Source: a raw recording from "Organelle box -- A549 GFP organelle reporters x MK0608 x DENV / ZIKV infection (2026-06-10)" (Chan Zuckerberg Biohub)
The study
Live A549 human lung adenocarcinoma cells carrying one GFP organelle marker and one mCherry virus reporter are filmed with or without dengue or Zika virus, and with the viral replication inhibitor MK-0608 or its solvent DMSO.

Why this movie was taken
It is one of 16 fields of the Zika virus plus DMSO condition (well C4), to set beside uninfected and MK-0608-treated wells. Top left: GFP-SEC61B (endoplasmic reticulum marker), maximum projection that may not span the whole cell depth. Top right: label-free phase, one plane. Bottom left: mCherry pAL17, a ZIKV translocation sensor; from general knowledge, not the record, such sensors are anchored in the ER and are designed to move to the nucleus when cut by the viral protease. Bottom right: merge, GFP green, mCherry magenta. Spinning-disk confocal, 0.352 µm per pixel. Only 4 frames, at 0, 6, 12 and 18 h after the first frame; filming began a few hours after virus was added, dose not given. Cells can move, divide or detach unseen between frames. Contrast is fixed, gamma 0.7; the brightest parts can saturate. No bleaching, drift or focus correction. Fields of one well may overlap.

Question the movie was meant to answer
In virus-exposed cells without the antiviral, do the ER marker's distribution, the sensor's location and the cells' appearance change over 18 h, and in which cells?

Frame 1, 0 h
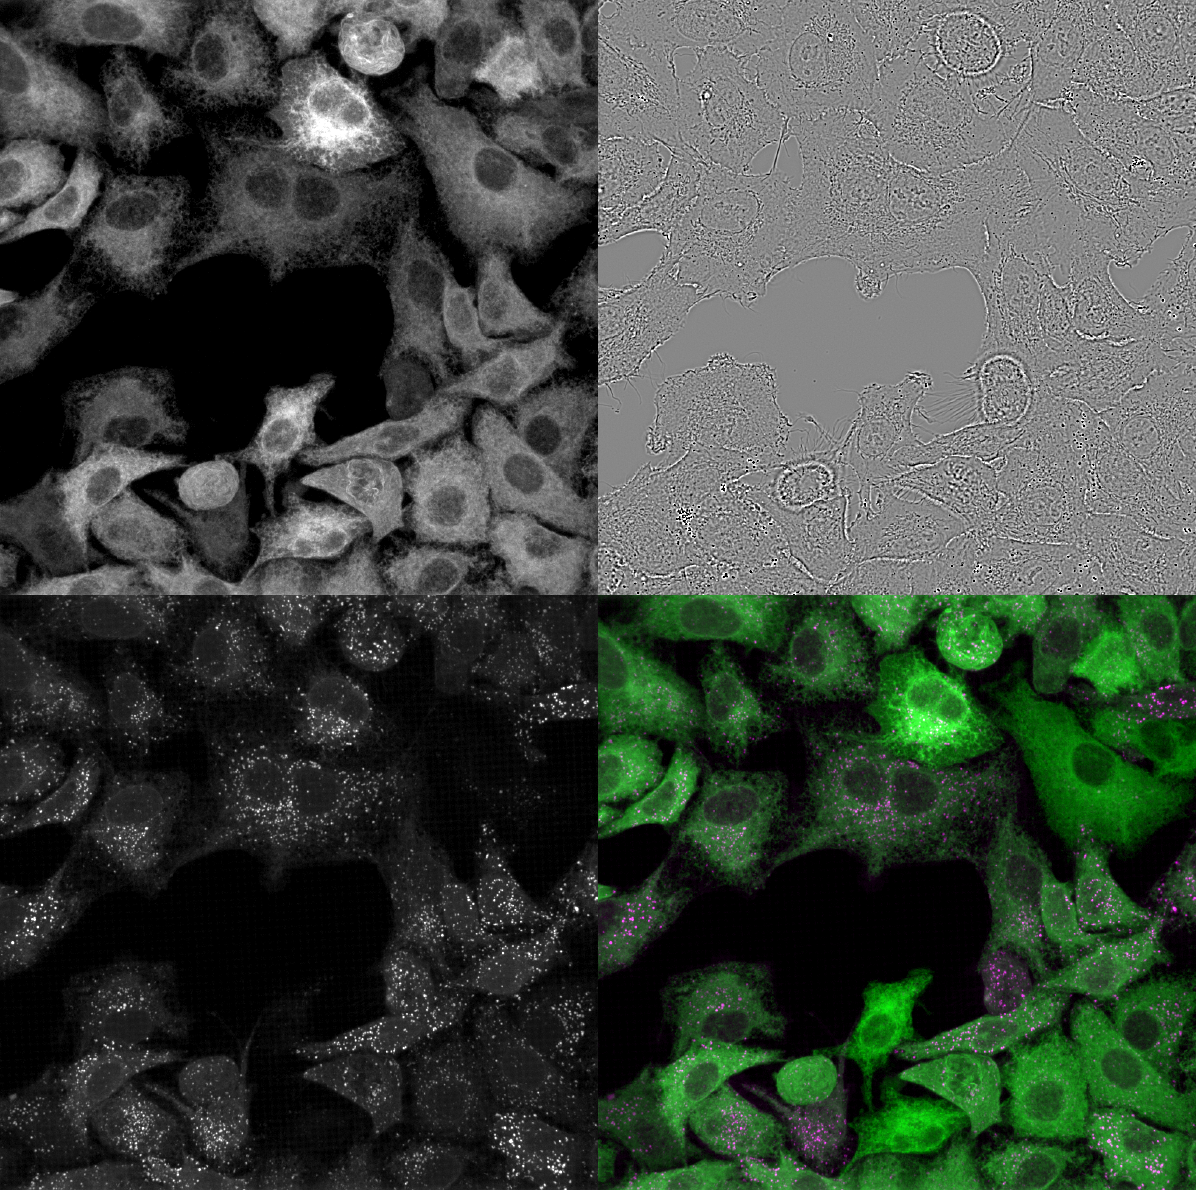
These A549 cells offer Zika virus the organelle it depends on, the ER. GFP-SEC61B tags a subunit of the Sec61 translocon, through which ribosomes thread new proteins into or across the ER membrane. From other work, Zika translates its polyprotein there, the viral NS2B-NS3 protease cuts it on the cytosolic face, and infected cells fold ER into replication compartments, often massed beside the nucleus. DMSO leaves viral replication unblocked, so the movie asks which cells remodel their ER and release the sensor into the nucleus.

A few hours after exposure, most cells show no clear sign of either. Their ER runs from the nuclear envelope into a fine peripheral network, as in the spread binucleate cell bordering the cell-free gap, and nuclei exclude the marker. SEC61B level varies widely, probably through uneven expression. The brightest cell, just above the binucleate one, already has dense ER beside a lobed nucleus, but uninfected wells contain such cells too, so neither trait alone marks infection. The sensor shows no strong nuclear accumulation: in the binucleate cell its diffuse signal is about equal in nuclei and cytoplasm, and the rest sits in puncta, often perinuclear. These may be lysosomes holding acid-resistant mCherry, or aggregates. Some cells, including the large one right of the binucleate cell, carry almost no sensor and could report infection only weakly. Three cells are rounded; at least one keeps long retraction fibres, and in two the ER no longer outlines a nucleus, which favours mitosis over poor attachment or death.

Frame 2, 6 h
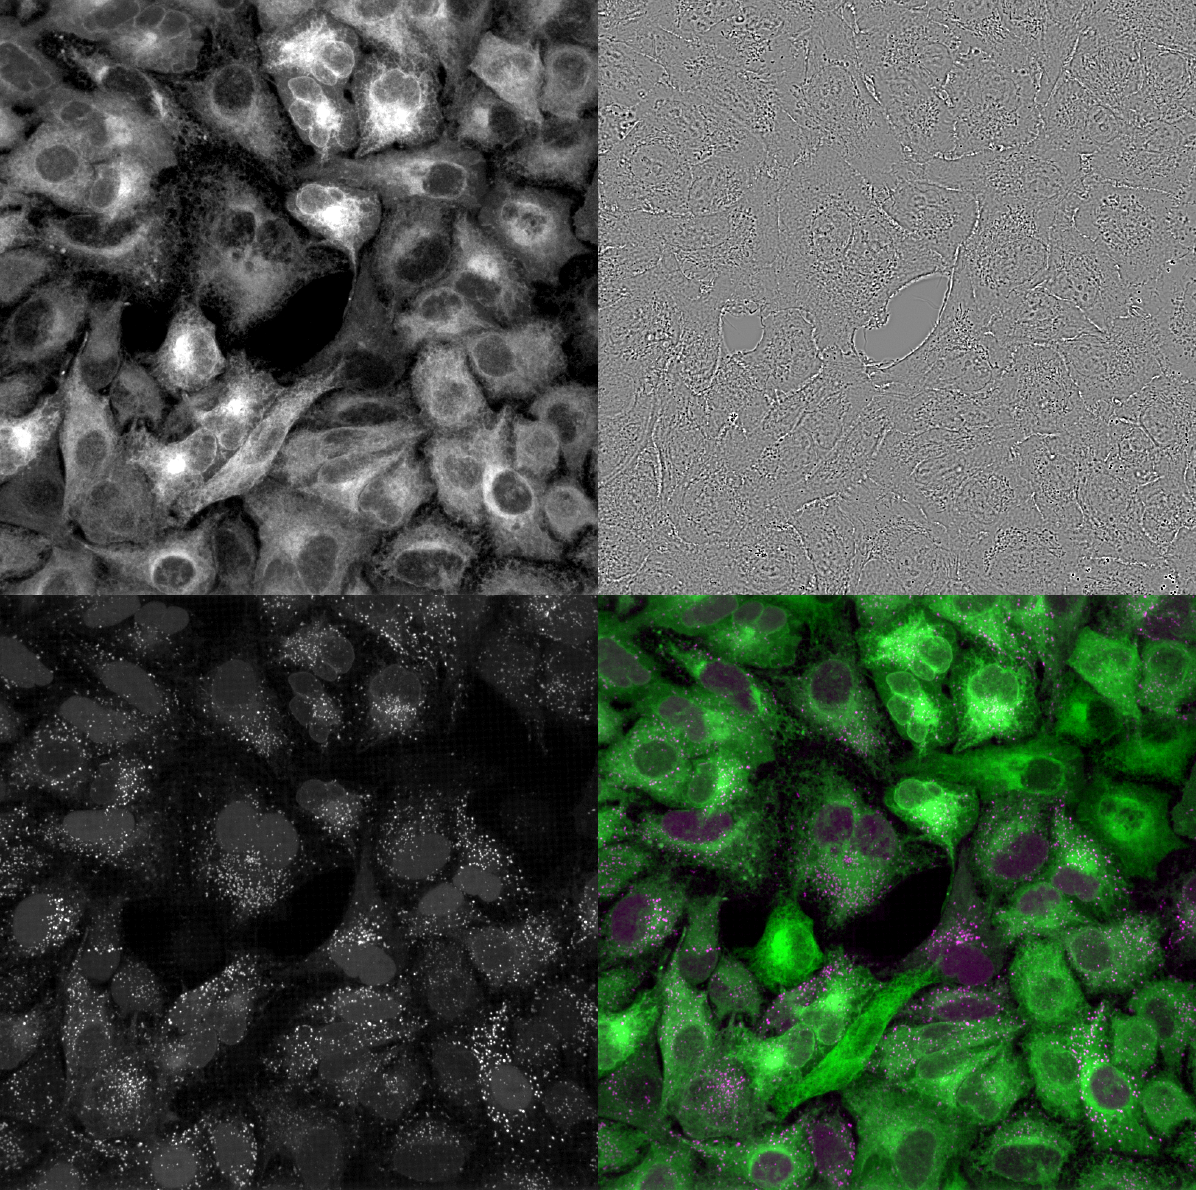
Many of these cells now appear to be making active viral protease. The sensor, weak in nuclei at 0 h, evenly fills many of them at 6 h, as expected if NS2B-NS3 has cut it from its ER anchor. The probable binucleate cell bordering the gap shows this in both nuclei, where sensor has about doubled while its diffuse cytoplasmic signal has not risen. Nuclei in two uninfected fields do not fill this way, and two fields with Zika plus MK-0608 show no clear filling at this time, so the change depends on virus that can replicate. The timing is plausible: a similar ER-anchored reporter began moving into nuclei about 8 h after dengue infection (PMC9640912). Puncta persist, probably because that pool is not cleavable. Some nuclei stay dark, and sensor-poor cells at the upper right remain hard to read.

The ER may be reorganising too: in several cells SEC61B has gathered into a dense mass beside the nucleus, often where the nucleus is indented or lobed. From other work, Zika's ER compartment bends nuclei into a bean shape (PMC8699624). The brightest examples, in the upper centre, are weak evidence, because their sensor still outlines the nuclear envelope as if uncut, and uninfected cells can also have multilobed nuclei with ER in the hollow.

Cells have meanwhile spread into most of the gap, and the conspicuous rounded cells are gone, most simply through completed division, though departure or detachment is possible. Widespread death is not evident.

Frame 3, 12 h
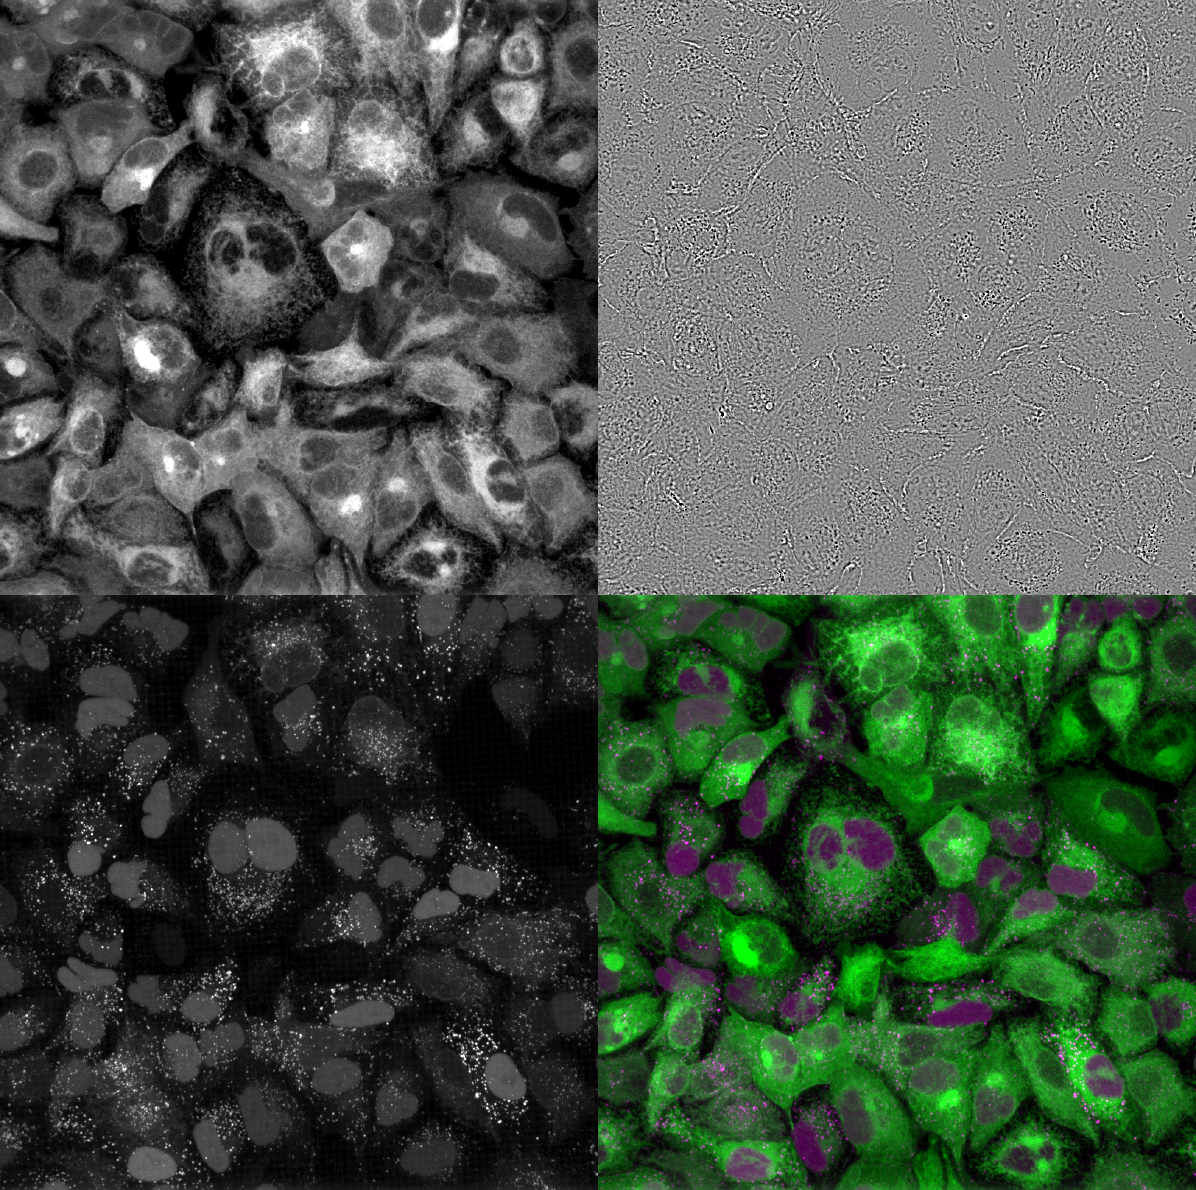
Cleaved sensor is still building up, so viral protease probably remains active and is acting in more cells. Nuclear sensor in both nuclei of the central binucleate cell is now 1.6 to 1.9 times its 6 h level and about ten times that of the surrounding cytoplasm, and more nuclei stand out from their cytoplasm. Nuclear brightness also depends on sensor expression, so it does not rank viral load. Uninfected nuclei at this time do not fill, and with MK-0608 only occasional ones do.

The ER is consolidating further. Broad juxtanuclear SEC61B haze has given way in many cells to compact, sharply brighter masses, several seated in nuclear indentations, as expected of maturing replication factories. In uninfected fields compact masses do not increase. In the binucleate cell, ER already lay beside and between the nuclei at 6 h; the mass is now better defined and its periphery looks sparse and granular. Sensor-poor cells can take part as well: a large one at the upper right has a mass in the hollow of a bean-shaped nucleus, and that nucleus is faintly but evenly filled with sensor above an almost empty cytoplasm, so it is probably infected and reporting weakly.

Other cells keep dark nuclei and evenly spread ER, so they may be uninfected or at an earlier stage. A few bright cells in the upper centre still hold sensor on the nuclear envelope, as if uncut. The gap has closed, and the layer shows no widespread death.

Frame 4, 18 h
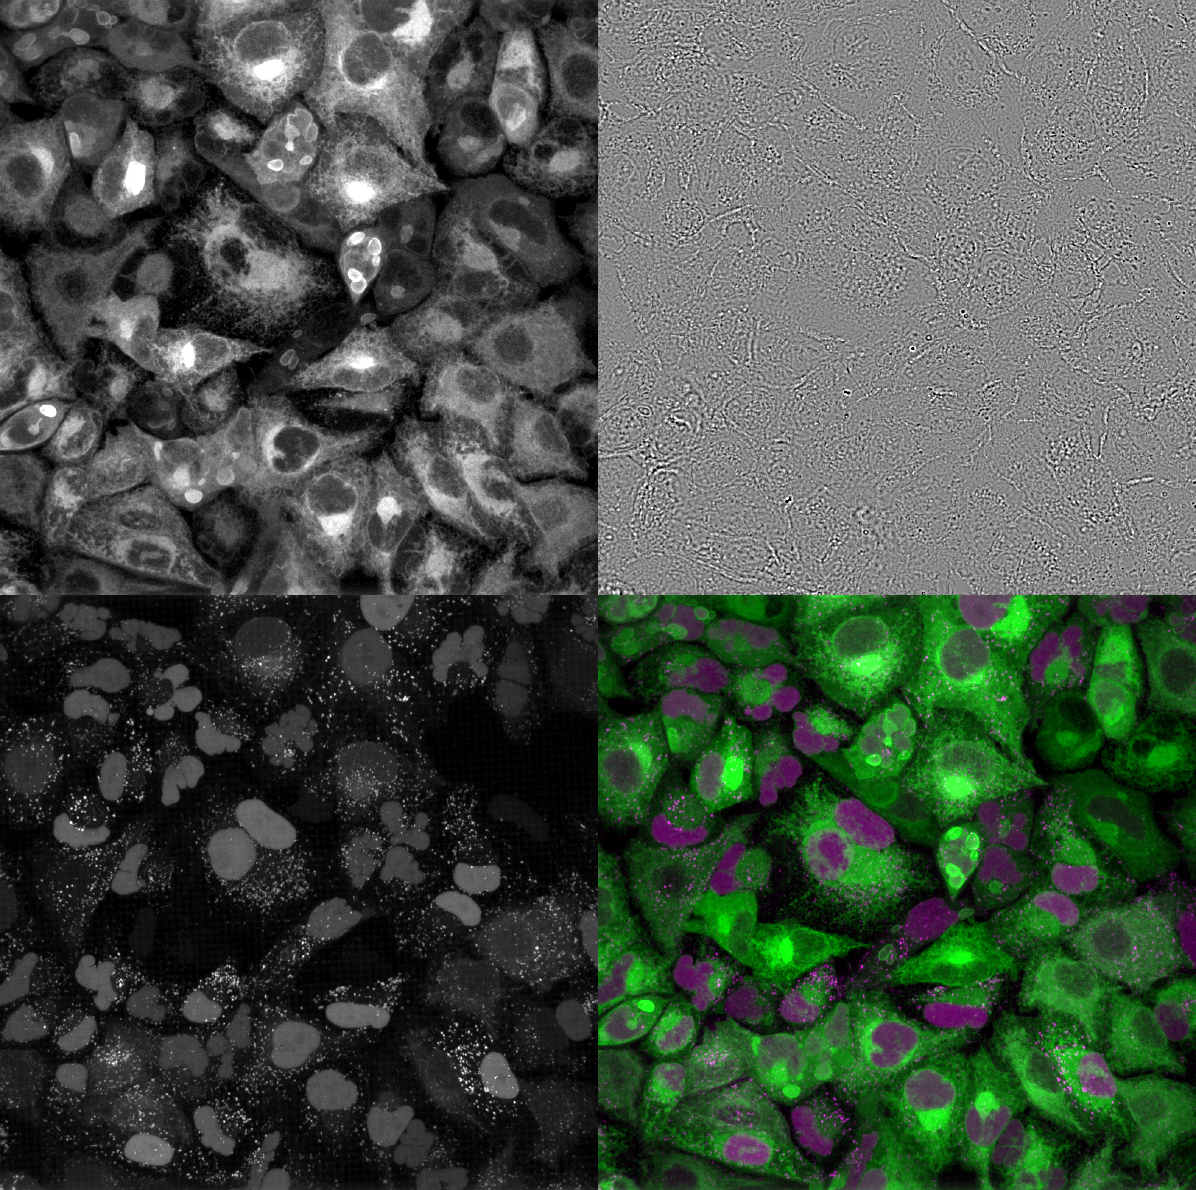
Cells are entering a later stage, in which the ER condenses further and nuclei deform more. In two large cells in the upper centre, diffuse perinuclear SEC61B has gathered into dense masses beside the nucleus. More sensor-filled nuclei are now crescent-shaped or deeply lobed around ER, probably because replication factories crowd them, although uninfected wells also hold some lobed nuclei. In both nuclei of the binucleate cell sensor has risen again, by roughly a third to a half over 12 h, so cleaved sensor is still accumulating. Its ER now lies asymmetrically around them, partly overlapping one.

Several cells go further. One above the binucleate cell, a small teardrop-shaped cell to its right, and others in the lower left contain rounded bodies with strong SEC61B rims or fillings. They are not all one thing: some enclose a sensor-filled nuclear lobe, so ER is probably wrapped tightly around part of the nucleus, while others hold no sensor and are more likely swollen or whorled ER. The teardrop cell probably derives from the larger angular cell seen there at 12 h, which already had a lobed nucleus around a compact ER mass. That suggests shrinkage and injury, though death is unproven.

The response stays uneven: some nuclei remain dark. The sensor-poor upper-right cell keeps its bean-shaped nucleus, its ER mass and its faint nuclear sensor, so the case for infection there stands. Most cells remain attached. Nuclei filled with sensor have also appeared in the Zika plus MK-0608 fields by now, but fewer than here, so the drug delays or reduces the response without abolishing it; uninfected nuclei still do not fill.

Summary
Zika replicates on ER membranes, where its NS2B-NS3 protease should cut the sensor from its anchor and let it enter the nucleus. SEC61B shows how the same membranes are reorganised. At 0 h, already hours after virus was added, most cells have spread-out ER and no strong nuclear sensor. By 6 h many nuclei are evenly filled with sensor, including both in the binucleate cell, and SEC61B has gathered beside some nuclei as cells close the gap. By 12 h nuclear sensor is brighter and ER masses are more compact, several sitting in nuclear indentations. By 18 h nuclear sensor has risen again, more sensor-filled nuclei are crescent-shaped or lobed, and several cells contain SEC61B-rimmed bodies. This order fits ongoing viral protein production and growing replication factories, which probably gather ER and deform nuclei. Cells do not change together: some keep dark nuclei and dispersed ER. Most stay attached, so any serious injury is limited to a few cells.

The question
Largely answered. Sensor becomes nuclear in many cells (0 versus 6 h), and this becomes brighter and more widespread at 12 and 18 h. In the binucleate cell nuclear sensor rises about fivefold over 18 h, from equal to the cytoplasm to about ten times it. SEC61B gathers into compact juxtanuclear masses, most clearly at 12 and 18 h. Appearance changes mainly as nuclear deformation; phase shows no widespread rounding or loss.

The other wells support a viral cause. In two uninfected fields nuclei never fill and compact ER masses do not increase. In two Zika plus MK-0608 fields, filled nuclei and masses are rare until 12 h and appear in a minority of cells by 18 h, so the response is delayed or reduced, as expected if it depends on replication. A second Zika plus DMSO field behaves like this one. Lobed nuclei, by contrast, are already present at 0 h and in uninfected wells, so lobing alone does not mark infection. Many cells cannot be tracked across 6 h gaps, sensor-poor cells report only weakly, and only one well per condition was compared.

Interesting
1. ER masses and nuclear sensor do not always match. Some very bright upper-centre cells still hold sensor on the nuclear envelope at 6 and 12 h, as if uncut, and two large cells there have dense masses by 18 h. Sensor is visible in them, so low expression is not the whole explanation; late infection or ER stacking by abundant tagged protein remain possible. Mismatch: fairly sure; cause: unsure. Test with NS3 and dsRNA staining, electron microscopy and matched-expression uninfected cells.

2. ER masses often occupy nuclear indentations. In other work the Zika ER compartment forms with the centrosome closely associated and makes the nucleus concave (PMC8699624), but already lobed nuclei, common in these uninfected cells, may also offer space. Association: fairly sure; causation: low confidence. Film nuclei and ER every few minutes with a lamin or DNA marker, then disrupt microtubules. Reports differ on their role: needed to organise the compartment (PMC8699624), but not for ER clusters to converge on the nucleus (PMC10754076).

3. At 18 h, the cell above the binucleate one, the teardrop cell and some lower-left cells contain SEC61B-rimmed or filled bodies. Some enclose sensor-filled nuclear lobes, others hold no sensor, so ER-wrapped nuclear lobes and ER whorls or swellings probably coexist. The first two cells probably already had lobed nuclei at 12 h. Two kinds of body: moderate confidence; cause, whether infection, failed mitosis or dying: low. Test with DNA dye, a caspase reporter and continuous filming.

